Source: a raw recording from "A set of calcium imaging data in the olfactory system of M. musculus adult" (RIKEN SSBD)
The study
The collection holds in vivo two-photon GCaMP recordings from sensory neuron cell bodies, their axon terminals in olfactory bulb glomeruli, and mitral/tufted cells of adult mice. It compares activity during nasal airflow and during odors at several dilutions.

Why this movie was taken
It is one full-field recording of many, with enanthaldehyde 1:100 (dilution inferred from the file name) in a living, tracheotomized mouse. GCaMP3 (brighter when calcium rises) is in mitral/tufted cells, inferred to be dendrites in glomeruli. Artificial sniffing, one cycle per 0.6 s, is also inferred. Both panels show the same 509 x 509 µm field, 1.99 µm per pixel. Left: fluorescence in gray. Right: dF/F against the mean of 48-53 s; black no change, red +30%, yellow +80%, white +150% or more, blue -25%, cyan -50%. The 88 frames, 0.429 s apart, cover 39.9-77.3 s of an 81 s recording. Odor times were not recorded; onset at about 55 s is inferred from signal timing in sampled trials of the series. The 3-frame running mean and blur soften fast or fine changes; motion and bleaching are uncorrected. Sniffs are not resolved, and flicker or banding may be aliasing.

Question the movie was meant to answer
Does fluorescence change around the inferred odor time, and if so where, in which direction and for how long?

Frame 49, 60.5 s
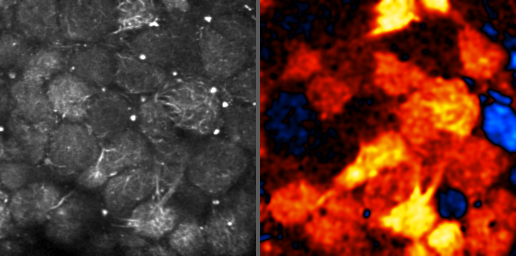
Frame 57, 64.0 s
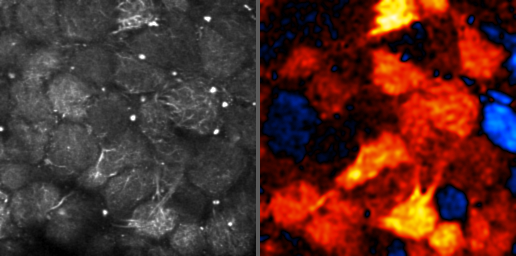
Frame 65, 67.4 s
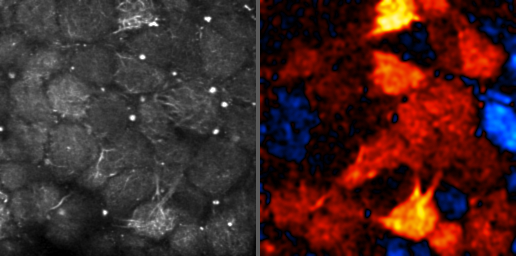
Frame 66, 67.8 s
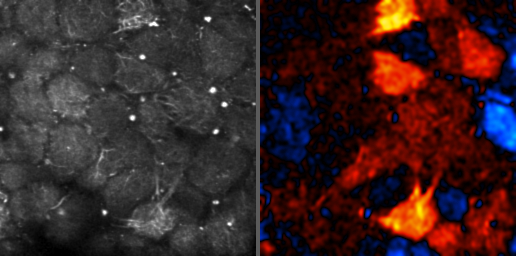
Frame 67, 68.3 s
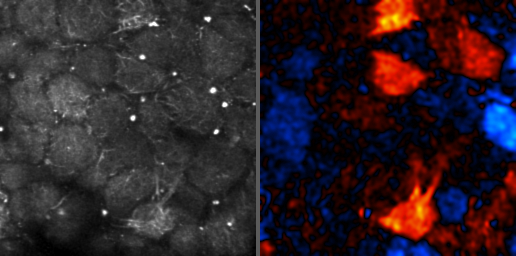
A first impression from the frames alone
The first off responder appears suppressed during the odor period, then turns to excitation as the main response collapses. Seen: the close-ups show a small domain at this position weakly below reference from about 60.5 s through 67.4 s. By 68.7 s it is clearly above reference, and later it holds 40-45%. The notes reported only the upturn from near baseline. Inference: if both signals come from the same tuft, it resembles the round holdout (low during odor, high afterwards) but switches about 3 s sooner. Release from inhibition or rebound would give this sequence, and the different delays could reflect different inhibitory sources. Late receptor input remains possible.

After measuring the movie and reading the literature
A glomerulus brightens at odor end, after dipping
In three of three repeats of the same smell in one mouse, one small cluster of nerve-cell branches in the olfactory bulb brightened strongly just as the other responses collapsed, and in one repeat clearly, in the others doubtfully, it had first dipped below its resting level, a pattern already described for this brain area.

Tests that could not be run come first: odor duration never changed, stimulus times are missing, no blank trial or sensory-terminal movie exists, and the glomerulus is cut by the frame. Offset locking and mechanism are therefore untested. One test came out partly against the claim: correction for baseline drift.

Mitral/tufted tufts can be excited by an odor, suppressed by it, or excited when it ends. Is one small edge glomerulus first suppressed, then excited as the main response collapses?

Seen. The upturn is secure in 3 of 3 trials: +45, +38 and +50% after odor end, crossing zero within about 0.2 s of the half-fall of the main response and ahead of every other late riser detected. Lateral motion can account for about 1%. Running averages cannot make a rise lasting over 8 s.

The preceding low phase reads -5.8, -10.0 and -2.7% against the 48-53 s reference, in mostly the same pixels. Only one trial of three dips below every drift model; in the main movie the answer changes with the model (+7.3 to -7.9% depending on the fit window), and in trial 1 nothing remains. Because the baseline was high early in the main movie, the choice of reference could exaggerate the dip there. In the opposite direction, bright surroundings mask suppression, so it may be deeper than it looks; the contaminating fraction was not measured.

The reader's account needs two more changes. The region first brightens by about 20% near 57 s, perhaps from neighbors' light, and is low only from about 60 s. It leads the round holdout by 1.3-2.0 s, not about 3 s.

Interpretation. Release from inhibition or rebound fits the timing but is not shown. Several results disfavor a simple rule: the deepest dip had the smallest rebound; the strongly suppressed neighbor never rebounded; the lower-centre region was excited both during and after odor. Of 178 field positions low in all trials, 142 stayed low and 5 rebounded, among them this glomerulus and the holdout; of 529 late-positive positions, 524 were not low before. Suppression may also arise in sensory input, since suppressed mitral/tufted calcium usually accompanies reduced glutamate.

Literature. Suppressed-then-activated mitral/tufted glomeruli, with release from inhibition proposed, are described in PMC13066794; offset responses tested with duration in other cells are in PMC3578271. The source paper was not found or read. What is left is the order of two OFF glomeruli in one animal: a modest further example of a known response type.

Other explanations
1. Late receptor input or OFF drive with no true prior inhibition, the dip being baseline drift: about 0.35. For: drift accounts for the dip in _1 and, with a line from 44.5 s or earlier, in main. Against: _2 dips beyond all models.
2. Suppression in the receptor neurons, then recovery or late input: about 0.25. For: MT suppression nearly always accompanies reduced glutamate input (PMC8059884). Against: +38 to +50% held for >8 s is more than recovery. No sensory-terminal movie of this field was available.
3. Two adjoining structures: about 0.05. Core pixels carry both signs; the cut edge and 4 um blur could hide overlap.
4. Motion, focus or display artefact: about 0.03 for the upturn. Shifts too small; axial movement is not measurable.
5. Fixed latency from onset: cannot be tested, all trials have similar timing. Sniff-burst offset responses (PMC3610170) are unlikely if sniffing was artificial (inferred).
Processing: the 3-frame running mean and blur cannot create a 45% rise lasting >8 s, but they limit timing to about +/-0.4 s and mix the core with its surround. Using 48-53 s as reference after an early high baseline (+11% in main), and leaving bleaching uncorrected, COULD create or exaggerate the dip. The excerpt starts at 39.9 s, so the earlier baseline is unseen. The frame edge hides most of the glomerulus.

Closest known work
PMC13066794 (opened), nearest: two-photon GCaMP6f in mouse M/T glomerular dendrites. Same: OFF-responding glomeruli suppressed during the odor; 'rebound excitation of glomeruli after suppression during odor presentations' named; release of odor-evoked inhibition proposed. Differs: 5 s odors, other odorants, population vectors. Left as new: only the order of two such glomeruli (1.3-2.0 s apart, 3 trials, one animal); staggered latencies were not in the passages read.
PMC3578271 (opened): juxtaglomerular OFF responses verified by varying duration; 4/7 inhibited cells rebounded. Differs: cell bodies, not M/T tufts.
PMC4219419 (opened): mitral cells occasionally showed off responses; none in almost 1000 tufted cell-odor pairs.
PMC8059884 (opened): MT suppression tracks reduced glutamate; rebound not described in passages read.
PMC3610170 (opened): offset responses from sniff bursts. PMC7335155 (opened): inhibitory responses in sensory neurons.

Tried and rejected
Lateral motion (<=1.2%), duplicate frames, clipping and adjoining opposite-sign domains do not explain the upturn. Baseline drift, tested with five linear windows and an exponential, is NOT rejected for the dip in _1 and is model-dependent in main. Surround subtraction at assumed fractions 0.3-1.0 deepens the dip but the true fraction is unknown. 'Suppression predicts rebound' fails across the field. The first sham search missed the visible holdout and was replaced by discs that find it.

